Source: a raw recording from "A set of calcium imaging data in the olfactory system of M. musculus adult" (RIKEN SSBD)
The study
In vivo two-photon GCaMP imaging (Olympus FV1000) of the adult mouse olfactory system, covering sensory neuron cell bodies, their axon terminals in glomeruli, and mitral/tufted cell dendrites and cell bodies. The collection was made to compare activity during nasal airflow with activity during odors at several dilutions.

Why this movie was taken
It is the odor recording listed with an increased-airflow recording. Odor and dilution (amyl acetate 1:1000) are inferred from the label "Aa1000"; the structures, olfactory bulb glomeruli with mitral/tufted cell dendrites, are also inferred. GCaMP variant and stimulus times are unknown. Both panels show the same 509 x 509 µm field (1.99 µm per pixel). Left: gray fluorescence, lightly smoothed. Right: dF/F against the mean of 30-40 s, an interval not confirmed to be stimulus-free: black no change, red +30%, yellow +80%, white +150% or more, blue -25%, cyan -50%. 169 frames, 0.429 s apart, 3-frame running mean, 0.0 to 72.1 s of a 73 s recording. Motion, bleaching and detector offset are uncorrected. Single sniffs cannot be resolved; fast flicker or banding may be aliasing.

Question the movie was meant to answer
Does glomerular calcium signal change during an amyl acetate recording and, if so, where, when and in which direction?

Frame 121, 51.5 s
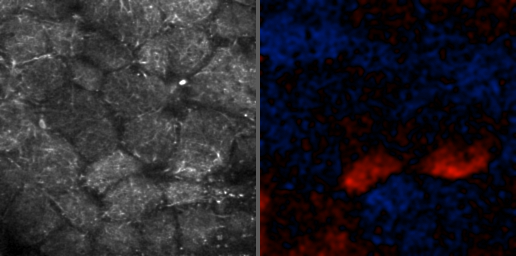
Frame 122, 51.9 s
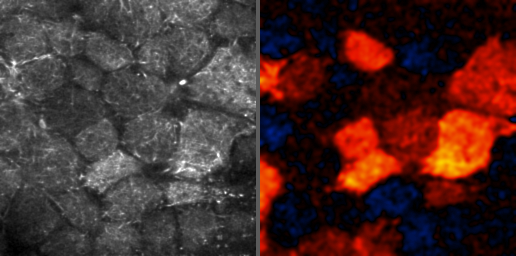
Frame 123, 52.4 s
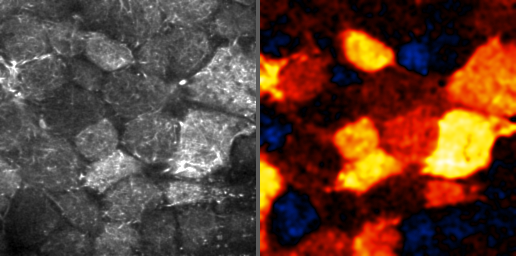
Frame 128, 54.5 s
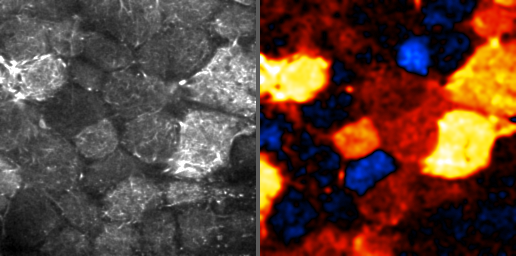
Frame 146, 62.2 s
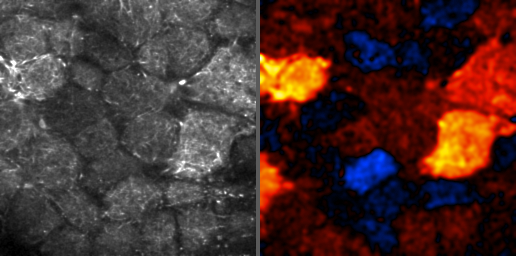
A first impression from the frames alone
A leading odor responder reverses to sustained suppression within about 2 s. Seen: this glomerulus is among the first two to rise, reaches about 80% above reference near 52.8 s, is about 15% below it by 54.5 s, and stays about 20% low to 62.2 s while its neighbour above remains raised. In the notes' comparison, it stays near 50% above reference in the airflow recording at this stage. Inference: excitation arrives first and is then overridden by delayed inhibition or by loss of its sensory and tonic input. Its early lead makes simple lack of odor input unlikely. A plateau lasting through the stimulus is more specific than GCaMP decay.

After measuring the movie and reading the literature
Glomerulus fires briefly, then goes quiet during odor
In one recording from a living mouse, one odor-processing unit in the brain's smell centre brightens for about a second when the odor apparently begins, then drops below its resting level for about 14 seconds and loses its usual small fluctuations; why is not known.

No test of cause could be run: there is one odor trial, no image of sensory terminals, no inhibition block and no breathing trace. What follows is a confirmed observation with an undecided mechanism.

The reversal is real. The glomerulus just above the lower-middle pair rises at 51.5 s, peaks at 52.8 s and is below rest by 54.5 s. It then stays about 17% low on the colour scale, or about 28% low in the linearised gray panel. Every frame from 54.5 to 68.6 s lies below its earlier mean by more than three standard deviations. Of 42 regions, 3 are suppressed during odor and 2 of those were first excited; none of 42 does this in the airflow movie. Motion, duplicated frames and averaging cannot produce a 34-frame undershoot that recovers.

Three details of the first reading change. Suppression outlasts the stimulus, judged from neighbours switching off near 62-63 s, by about six seconds. The early lead is partly scan order: in the onset frame a large glomerulus is lit only in its lower rows, although the target still leads some scanned later. In the airflow movie the response declines rather than holding at +50%.

During the plateau the glomerulus's shared fluctuation disappears (0.5% against an earlier minimum of 2.1%; split-half correlation -0.40 against 0.82), and the second panel agrees. I infer that ongoing activity largely stopped. This is not a signature of one mechanism: a glomerulus that was never excited loses fluctuation equally, 6 of 39 non-suppressed regions also do, and fluctuation generally scales with brightness. The other excited-then-suppressed glomerulus keeps its fluctuation.

Loss of sensory drive, by adaptation or silencing of receptor neurons, fits the brief burst, a fall no faster than an odor-off decay, and late recovery. Inhibition within the bulb fits almost as well. Receptor-level inhibition is also possible, since flow onset alone gives a small rise and undershoot here. Two measurements weaken the drive-loss view: the glomerulus is not low at time zero, and undershoot after the airflow step is common (13 of 42 regions).

The nearest opened paper, PMC8059884, reports biphasic responses in 3.5% of glomerulus-odor pairs and links calcium suppression to reduced glutamate. PMC8474650 reports complex output dynamics absent from input, favouring the bulb. What is left as new is a single-trial contrast in one glomerulus: sustained excitation by airflow, reversal by odor. The probable source paper could not be read and likely plots this recording. Repeat trials with sensory terminals imaged in the same glomerulus would decide.

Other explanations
1. Delayed feed-forward or lateral inhibition in the bulb (about 38%). For: strongly active neighbours; a purely suppressed glomerulus in the same field with equal fluctuation loss; PMC8578712 finds mitral/tufted suppression persists under GABA-B block, so it is largely not presynaptic. Against: target stays low after neighbours switch off, while (153,54) rebounds to +34%. Not excluded.

2. Receptor-level inhibition by the odor behind a brief flow or odor transient (about 12%). For: flow onset at 1-2 s alone gives a small rise and undershoot here in both movies (+32% then about -12%; +26% then -11%); the silent-from-onset glomerulus shows the same flat state. Against: the odor peak is about four times that transient, and the airflow step is sustained.

3. Breathing or flow change at odor onset (about 5%). Against: adjacent glomeruli stay high; increased flow raises this one.

4. Motion, focus, bleaching, frame duplication or display (below 5%). Against: drift below 0.2 px, recovery by 70 s, both panels agree.

5. Indicator decay alone: accounts for the fall, not a 14 s undershoot; rejected.

Processing: the 3-frame mean cannot make a 34-frame undershoot from values at or above baseline; it damps fluctuation equally before and during. The scan order and 3-frame mean do limit onset ranking. The reference window sets zero but does not create the change. The excerpt does not matter: the whole movie was measured.

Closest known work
Nearest, PMC8059884 (opened, passages read): glutamate on mitral/tufted dendrites; 3.5% (26/748) of glomerulus-odor pairs biphasic, 7.2% purely suppressed; calcium suppression usually came with a glutamate drop. Same: excitation and suppression in one glomerulus. Differs: many pairs, 3-4 s odors, no airflow contrast in passages read. Left as new: only the same-glomerulus contrast, sustained excitation to airflow but reversal to odor, and the flat plateau, in one trial.

PMC8578712 (opened): suppression persists under GABA-B block.

PMC8474650 (opened): 62/500 output glomerular measurements had complex dynamics not seen in input, including polarity change between repeated pulses (18/500); reversal between pulses, not within one; favours a bulbar origin.

PMC11908152 (opened): polarity changes with concentration; attributes them to inhibition, not rapid adaptation.

PMC7198493 (opened): depolarization-induced silencing of receptor neurons, mainly without OMP.

PMC6597857 (opened): odor-evoked suppression sparse in single mitral and tufted cells.

PMC7335155 (opened): receptor-neuron inhibitory responses seen more easily in glomeruli than in cell bodies.

PMC3610170 (opened): awake and anesthetized output dynamics; no matching reversal in passages read.

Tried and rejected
Against my reading:
- Fluctuation loss is not specific: 6 of 39 non-suppressed regions in the odor movie, 5 of 41 non-suppressed regions in the airflow movie, and the never-excited (153,54).
- Fluctuation scales with level across regions (Spearman 0.75, n=42); among regions with plateau below +10% the relation is weak (0.29, p=0.15). Lower activity alone may therefore explain part of the loss.
- Target not low at time zero.
- Undershoot after stimulus: 2 of 42 regions pass the 3 SD criterion in the odor movie, but hand-drawn regions show more (below -18%, UR -17%, UL -19% at frame 155), so outlasting is not unique.
- Small rise and undershoot at flow onset without an evident odor step, both movies.

Rejected tests: Gaussian high-pass fluctuation measure (edge contamination; it gave 5.9% in plateau) replaced by local detrending. Single-frame recovery from the running mean too noisy to rank onsets. Early lead as evidence for sensory drive: weakened by scan order. Bleaching, motion and duplicate frames rejected. Positive control for the fluctuation test: excited-then-suppressed (111,50) keeps its fluctuation (3.1%, r 0.75). All ten searches used.

